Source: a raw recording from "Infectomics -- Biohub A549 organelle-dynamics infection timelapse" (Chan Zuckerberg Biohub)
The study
Live human lung adenocarcinoma A549 cells carrying a fluorescent organelle reporter were filmed in 3D on the Mantis label-free and light-sheet microscope, uninfected or infected with Zika or dengue virus. With this marker the record lists uninfected (wells B1, B4) and dengue, MOI 5 (wells B2, C4), 12 fields each.

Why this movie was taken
It is one uninfected control field (well B4; no virus or vehicle added) for comparison with the dengue fields. Top: fluorescence, green = TOMM20 (mitochondria), magenta = mCherry viral infection sensor. From general knowledge, not the record, such sensors are anchored in the endoplasmic reticulum and move into the nucleus once cut by viral protease. Bottom: label-free phase of the same field, one plane. 33 frames, 28.3 min apart, 3.5 to 18.58 h after the plate's other wells were infected (taking the archive's time as the first frame); 0.178 µm per pixel. Fluorescence is a projection that may not span the cells' full depth, with fixed contrast and gamma 0.7; the brightest parts can saturate. Bleaching, drift and focus were not corrected. Fields of one well may overlap. The field was not chosen for any event.

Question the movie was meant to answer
Without virus, how do the mitochondria, the sensor's location and brightness, and the cells' shape and number behave over about 15 h?

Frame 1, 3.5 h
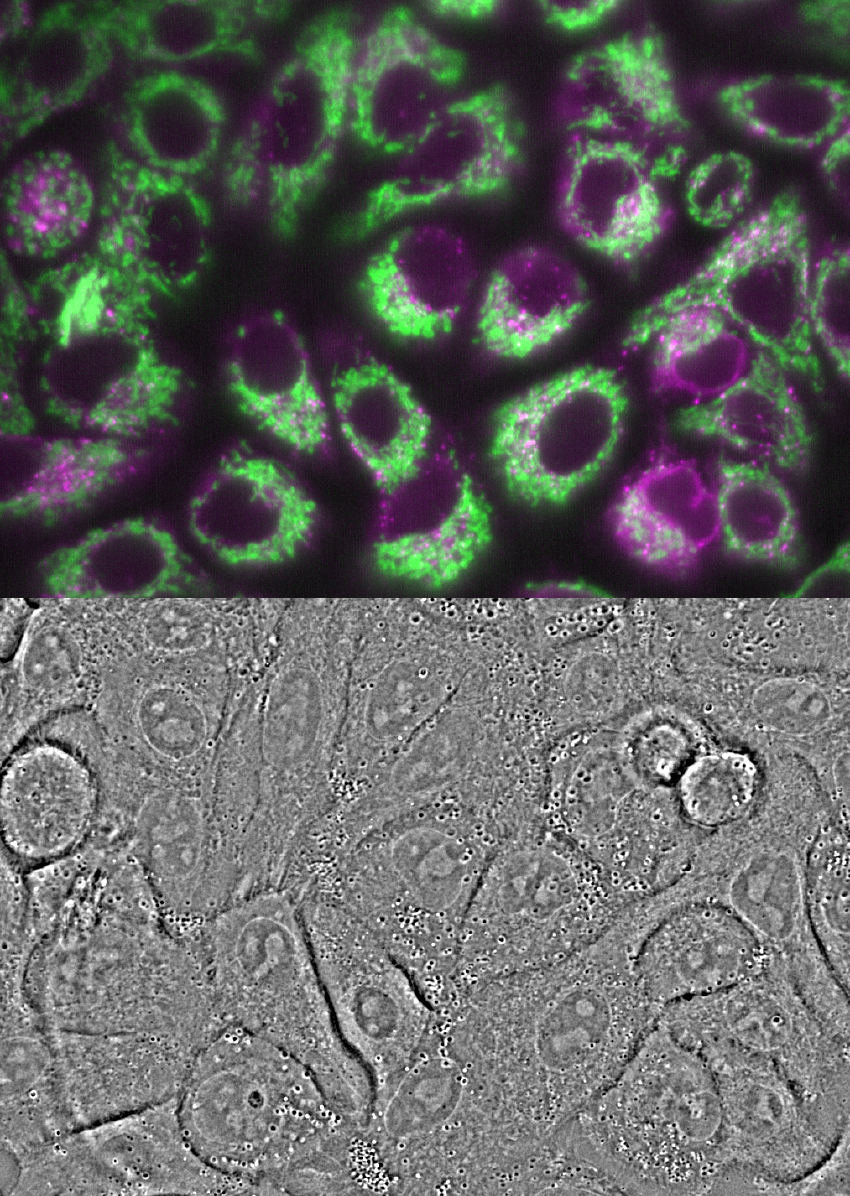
These A549 lung carcinoma cells form a nearly confluent sheet, and with no virus they set the baseline for the dengue wells. TOMM20, a receptor of the outer-membrane import complex, marks mitochondria, which normally divide, fuse and travel along microtubules. The mCherry sensor should stay tethered to the ER unless a viral protease cuts it, so the test is whether mitochondrial layout and sensor location hold steady while cells move, divide or die.

Most cells now look spread and healthy, with smooth oval nuclei and clear nucleoli in phase. Their mitochondria crowd around the nucleus as rings or one-sided crescents of short, packed elements, with looser threads in some neighbours. One cell near the left edge holds a dense TOMM20 bundle matching coarse streaks in phase, possibly clumped mitochondria.

The sensor is uneven from cell to cell, probably reflecting expression level: mostly faint, with puncta among the mitochondria that may be lysosomes or sensor aggregates. Several nuclei carry a dim haze, strongest in two cells on the right. Without virus this cannot be viral cleavage; sensor above or below the nucleus, or some untethered protein, could explain it.

A large rounded cell at the left edge, its mitochondria scattered throughout, may be in mitosis. Two small, touching round cells could be new daughters or dying cells; later frames should decide.

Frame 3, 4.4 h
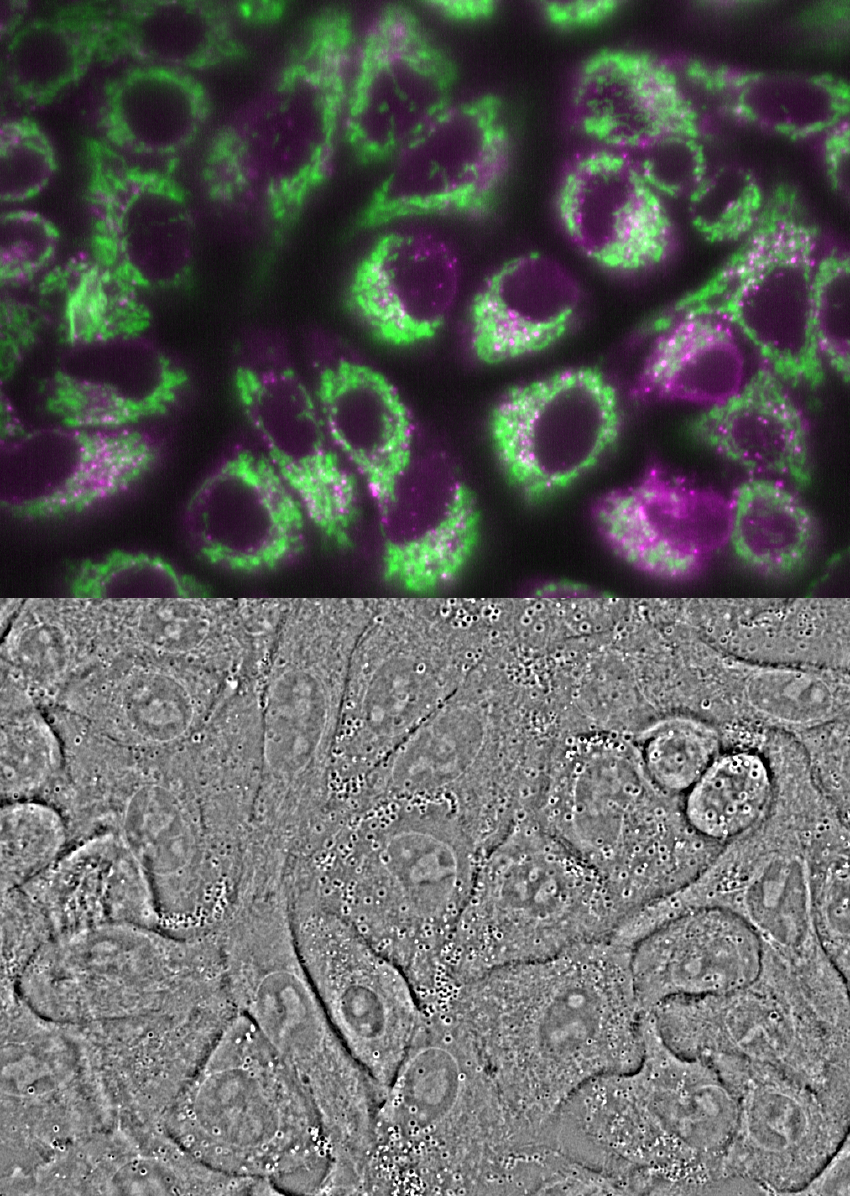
The uninfected sheet is still proliferating. The rounded cell at the left edge was still single at 4.0 h and has been replaced by two adjacent cells by 4.4 h, so it was in mitosis and has divided within one frame interval. Its scattered mitochondria went to both daughters, where TOMM20 already outlines a dark nuclear area in each, as expected once the nuclei re-form.

The two small round cells are probably slightly older daughters rather than dying cells: the upper one is flattening, shows a smooth nucleus in phase and has gained a visible TOMM20 ring, though its partner remains rounder.

Interphase cells keep perinuclear mitochondria while moving; one elongated cell slides down between its neighbours, carrying its nucleus and mitochondria along. The dense TOMM20 bundle loosens into dimmer strands, by unclumping or by a shift in depth.

Sensor puncta persist and no cell clearly moves sensor into its nucleus. In the brightest cell, the sensor now blurs the nuclear outline, possibly because ER overlies it.

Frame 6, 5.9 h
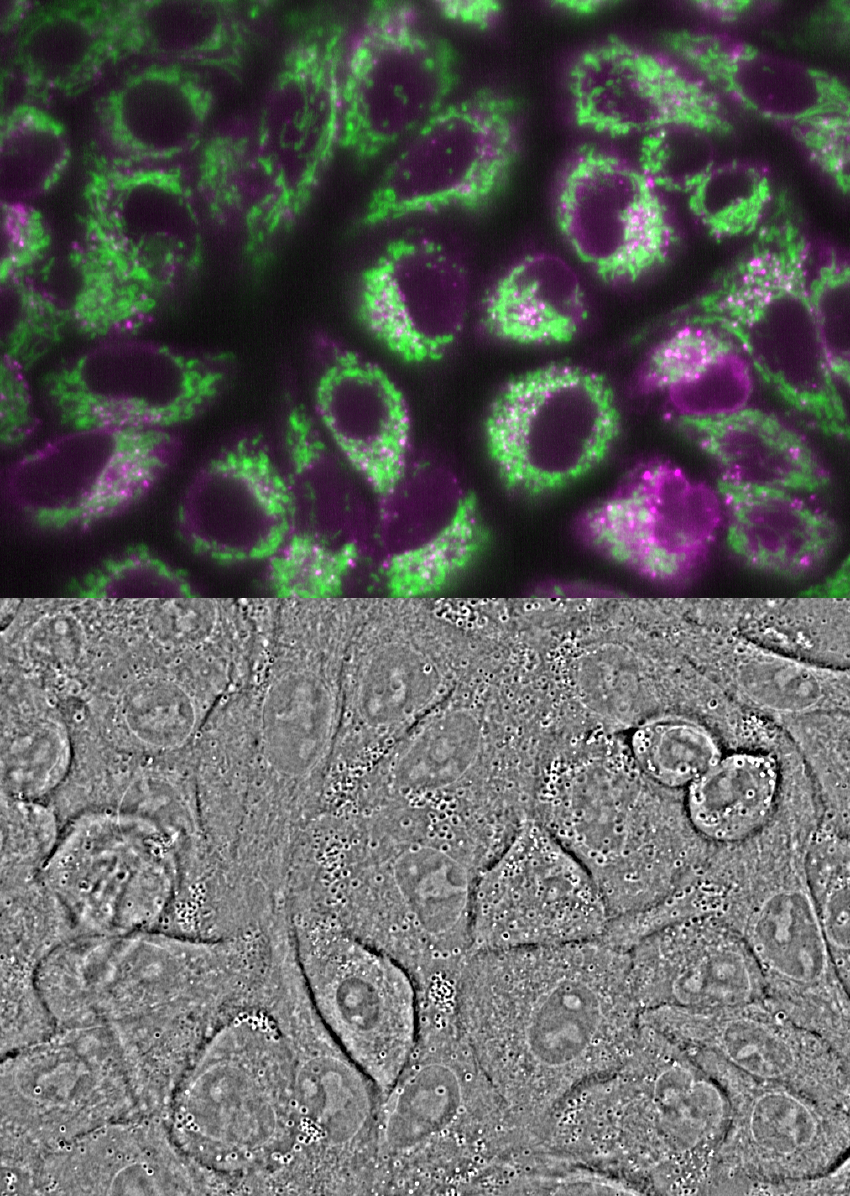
The sheet keeps rearranging while most cells hold their own mitochondrial layout, the expected uninfected baseline. Most central rings and crescents persist for 1.5 h, but in the smaller, right-hand crescent cell TOMM20 starts closing in over part of the nuclear area by 5.4 h, so organelles can shift without division. The elongated cell goes on sliding down between its neighbours, its nucleus about 28 µm from its 3.5 h position. Most mitochondria travel ahead of the nucleus and a small patch trails behind, so the organelles probably move together, held by the cytoskeleton.

The cell with the dense TOMM20 bundle has rounded up in phase, and its mitochondria now form an open mesh. Its coarse streaks persist, which weakens my suggestion that they were clumped mitochondria. The rounding could precede mitosis, but no condensed chromosomes are clear.

The upper daughter at the left edge is flattening around a visible nucleus. The small round pair stays intact, with TOMM20 around a nucleus in the lower cell, but spreads slowly for daughters, so their origin remains uncertain.

The upper bright-sensor cell has a dark nucleus inside a sharp sensor rim. Sensor still veils part of the nucleus in the lower one, a background that dengue scoring must allow for.

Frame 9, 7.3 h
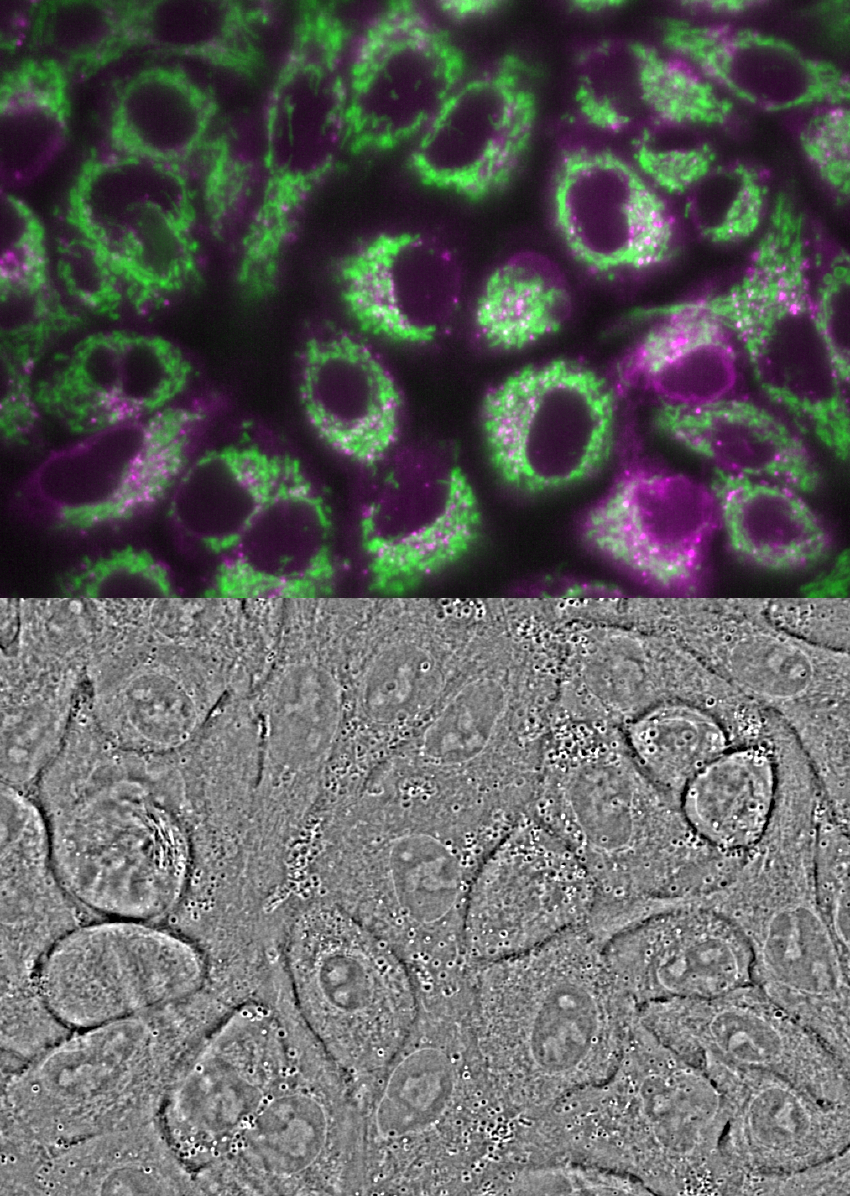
The uninfected sheet keeps its baseline: cells change place and shape while most perinuclear mitochondrial rings and crescents persist. The sliding cell reaches the bottom of the field, its nucleus about 34 µm from where it began, and presses against another cell so that their nuclei lie side by side. The spindle-shaped neighbour it passed moves little; by 7.3 h it has drawn in its pointed ends and broadened into an oval around a fuller TOMM20 ring, probably as it gains room to spread.

In the smaller, right-hand crescent cell, mitochondria have gathered by 6.3 h into a compact knot over part of the nucleus.

Below the streaked cell, a flat neighbour rounds into a sharply edged oval by 7.3 h, and its TOMM20-free centre becomes two lobes split by a thin seam. It may be entering or passing through mitosis, but a deeply folded nucleus would look similar, because phase shows a crease there earlier and no clear chromosomes.

The streaked cell stays round without dividing. A smooth, weak TOMM20 haze lies on its most strongly striated part and holds less sensor than its surroundings, so a dense fibrous inclusion that excludes ER is possible. The small round pair becomes more angular.

The two bright cells' nuclei stay dimmer than their cytoplasm.

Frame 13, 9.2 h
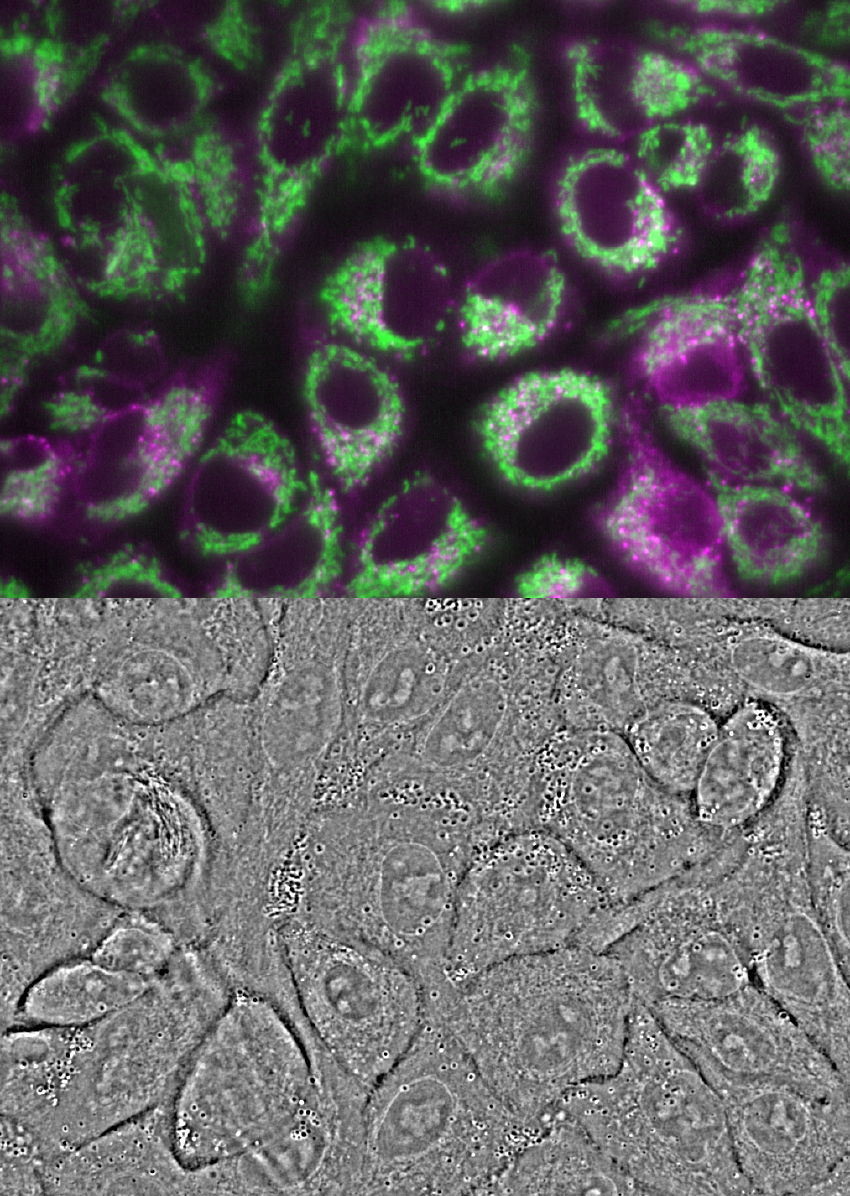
The uninfected sheet is still dividing: the cell below the streaked one completes mitosis. It becomes a sphere with scattered mitochondria at 7.7 h, and two smaller cells share its place by 8.2 h, so it divided within about 28 minutes. By 9.2 h the daughters are angular and one is elongating, each with its own mitochondria. This settles the 7.3 h doubt: the seamed centre was probably a folded nucleus in a cell already rounding for mitosis, not two separated daughters.

In the right-hand central cell, the knot of mitochondria slides off the nucleus by 8.7 h and gathers as a cap on one side, exposing the nuclear area under a thin sensor rim. Nuclear turning or organelle sliding could do this; the rim fits sensor in the nuclear envelope, which is continuous with the ER.

The streaked body now sits within a wider flat outline, suggesting it overlies or lies inside another cell. In the lower bright-sensor cell, the nuclear outline sharpens at 7.7 h, then blurs, so this background fluctuates without virus.

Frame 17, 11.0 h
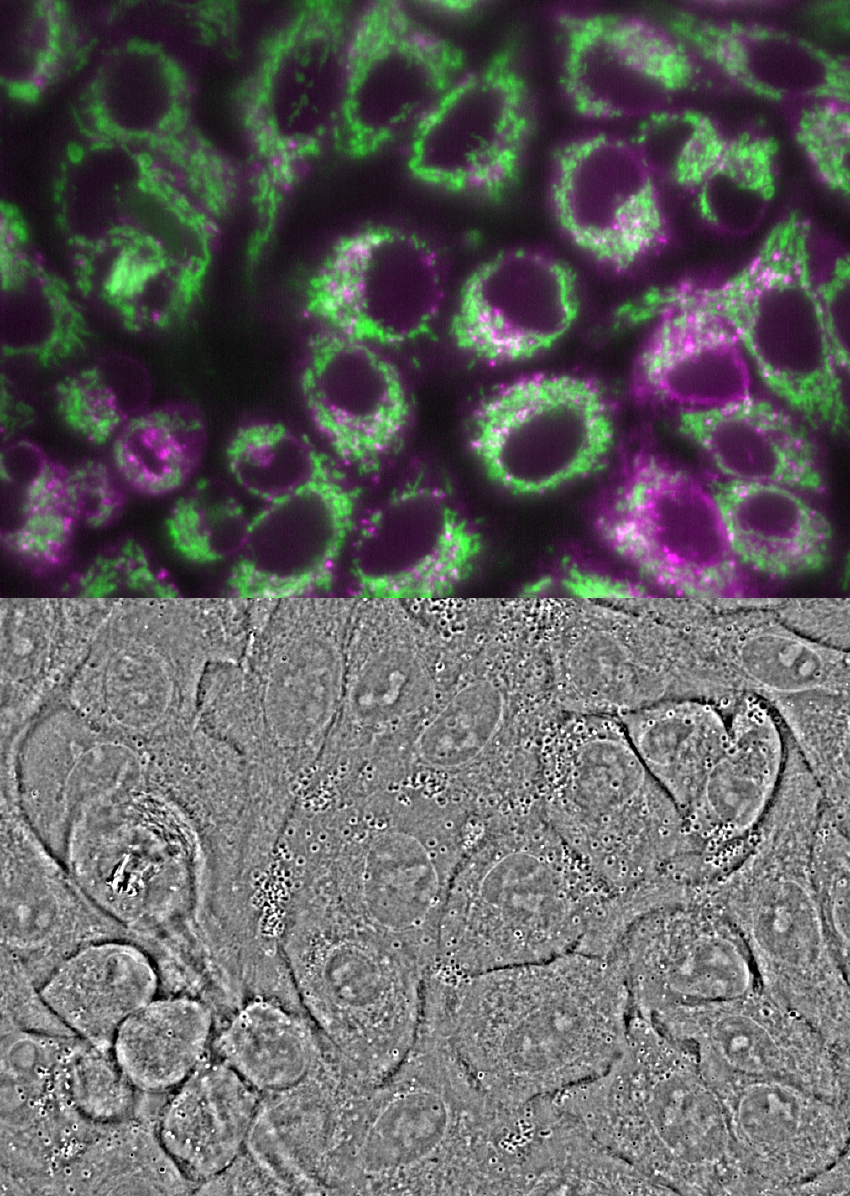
The uninfected sheet keeps proliferating, with two more divisions at the lower left. A tent-shaped cell rounds up by 9.6 h, its mitochondria scattered around a dark centre crossed in phase by a faint line, probably the metaphase plate. Two daughters sit in its place by 10.1 h, and by 11.0 h each has a TOMM20 crescent beside a dark nuclear area. Membranes stay out of the chromosome region, and a compact sensor patch passes almost whole to the upper daughter, so division alone can make sister cells differ in sensor.

The flat sensor-bearing neighbour, still spread at 10.1 h, is a large sphere with scattered mitochondria by 10.6 h. By 11.0 h two smaller round cells lie in its place, so it has divided too, apparently unequally in projection.

The streaked body lies beside a clear oval nucleus within the flat outline, supporting two overlapping or nested cells. A dense TOMM20 bundle forms in it again from 9.6 h, on its coarsest phase streaks, so streaks and TOMM20 signal share one structure. The right-hand capped central cell regains a thin mitochondrial ring, so its clearing was reversible. The upper bright cell's nucleus stays dark inside a sensor rim, and the lower one's stays hazier.

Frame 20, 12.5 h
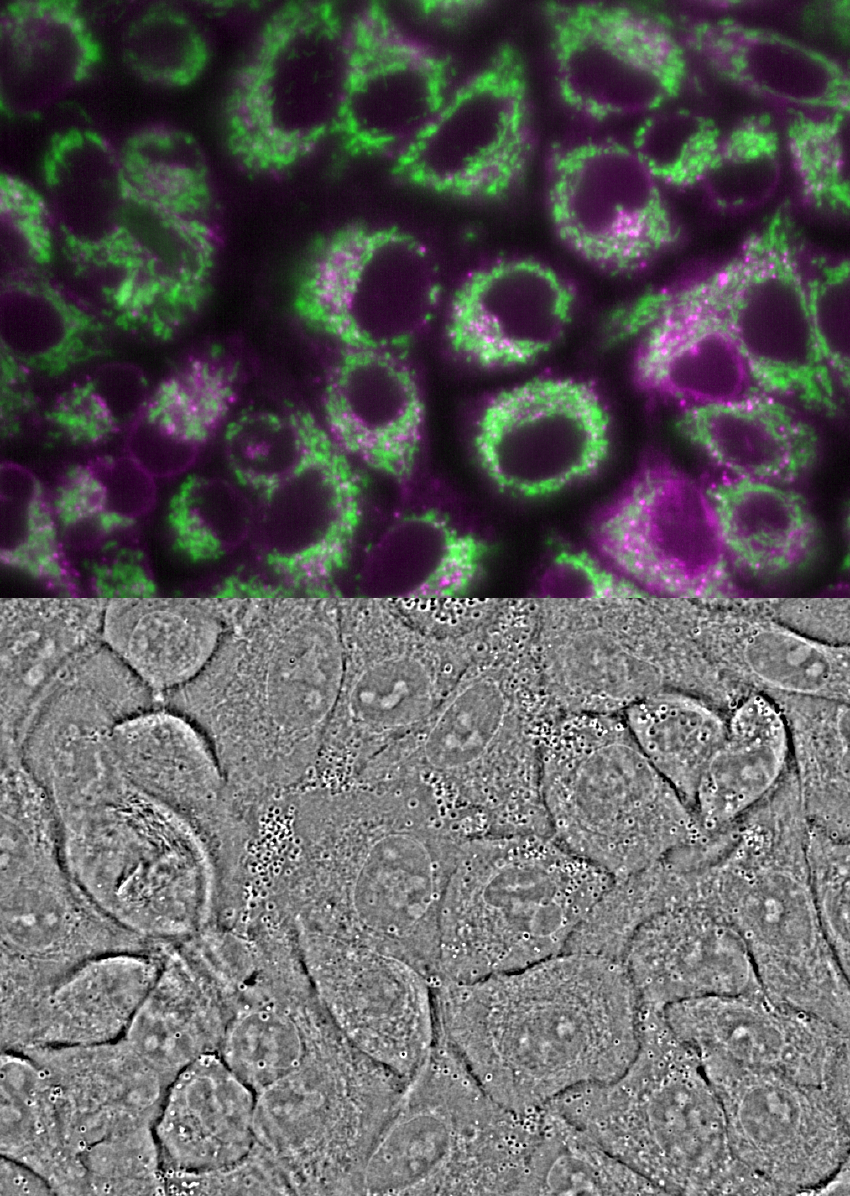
The uninfected sheet adds another division, at the upper left. A flat cell contracts into a compact polygon by 11.5 h, and two round cells sit in its place by 12.0 h. By 12.5 h they are spreading apart but joined by a thin thread with a bright dot, probably the intercellular bridge and midbody, so separation may lag behind division. Each has inherited mitochondria, a ring in the upper daughter and a filamentous patch in the lower.

The sensor-rich sisters at the lower left are re-forming interphase cells. Both place their nuclei side by side and gather mitochondria on opposite outer sides, a mirror layout expected after division. Thin sensor rims outline their nuclei, as expected of ER-anchored protein in rebuilt nuclear envelopes.

In the ringed cell beside the small round pair, scattered sensor puncta draw together into one cluster against the nucleus by 12.5 h, probably by transport toward the centrosome. The sensor patch in a smaller daughter at the lower left moves inside its mitochondrial ring, probably cytoplasm overlying or indenting the nucleus. Elsewhere mitochondrial rings persist, and both bright cells' nuclei stay dimmer than their cytoplasm.

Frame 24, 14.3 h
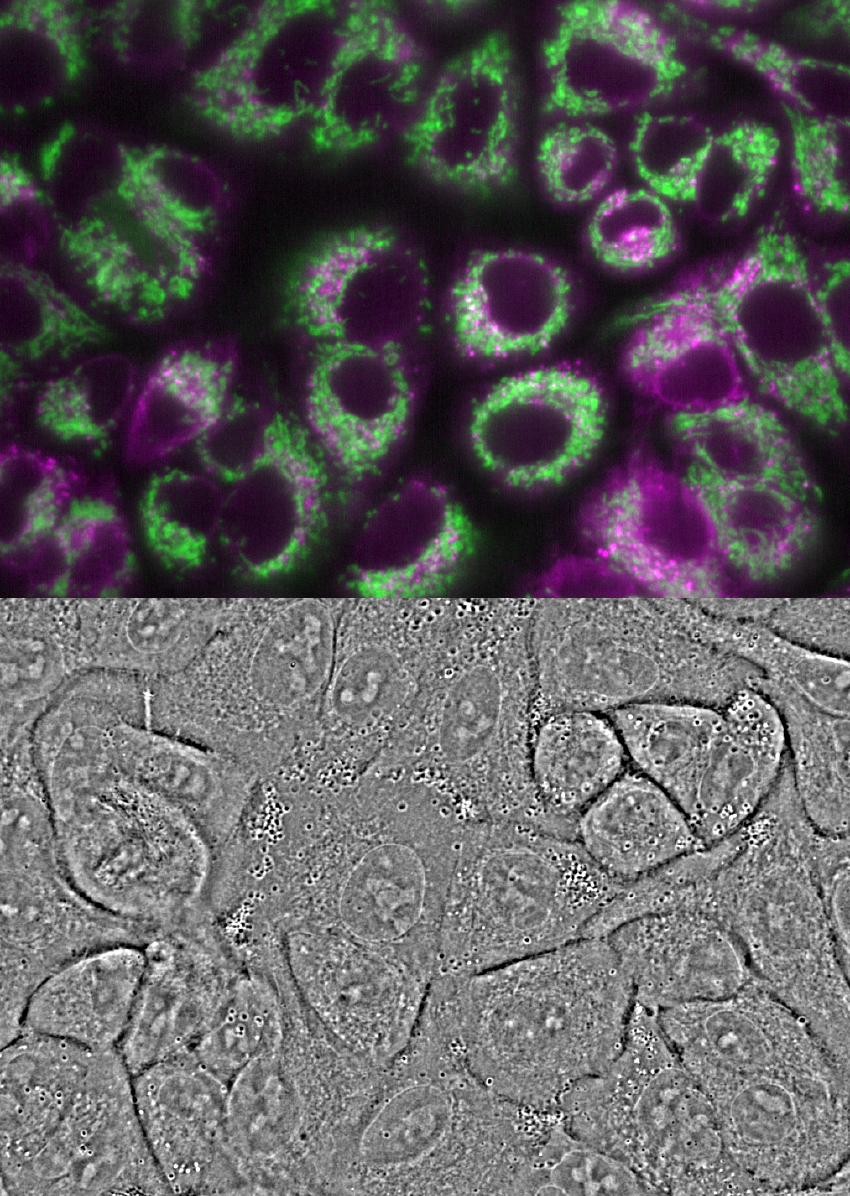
The uninfected sheet adds another division, in the cell beside the small round pair. Its mitochondria still ring the nucleus at 12.9 h. By 13.4 h it is a sphere with TOMM20 scattered through it, and by 13.9 h it is two round daughters, each with a narrow TOMM20-free bar, probably the separated chromosomes. By 14.3 h these bars have widened into ovals enclosed by mitochondrial rings, as expected when nuclei re-form.

The mother's sensor cluster, gathered before mitosis, passes almost whole to the lower daughter, settling beside its new nucleus on the side away from its sister. Compact sensor bodies, possibly lysosomes or aggregates, can thus be inherited unequally, while mitochondria and dimmer sensor reach both daughters.

The thread between the upper-left sisters persists although both have flattened and the lower one's nucleus shows nucleoli, so their final separation may lag division by over two hours. The lower sister now lies against the streaked body, so two nuclei sit beside that body.

The sensor-rich lower-left sister elongates, its mitochondria still to one side. Elsewhere the central rings persist, and both bright cells' nuclei stay dimmer than their cytoplasm.

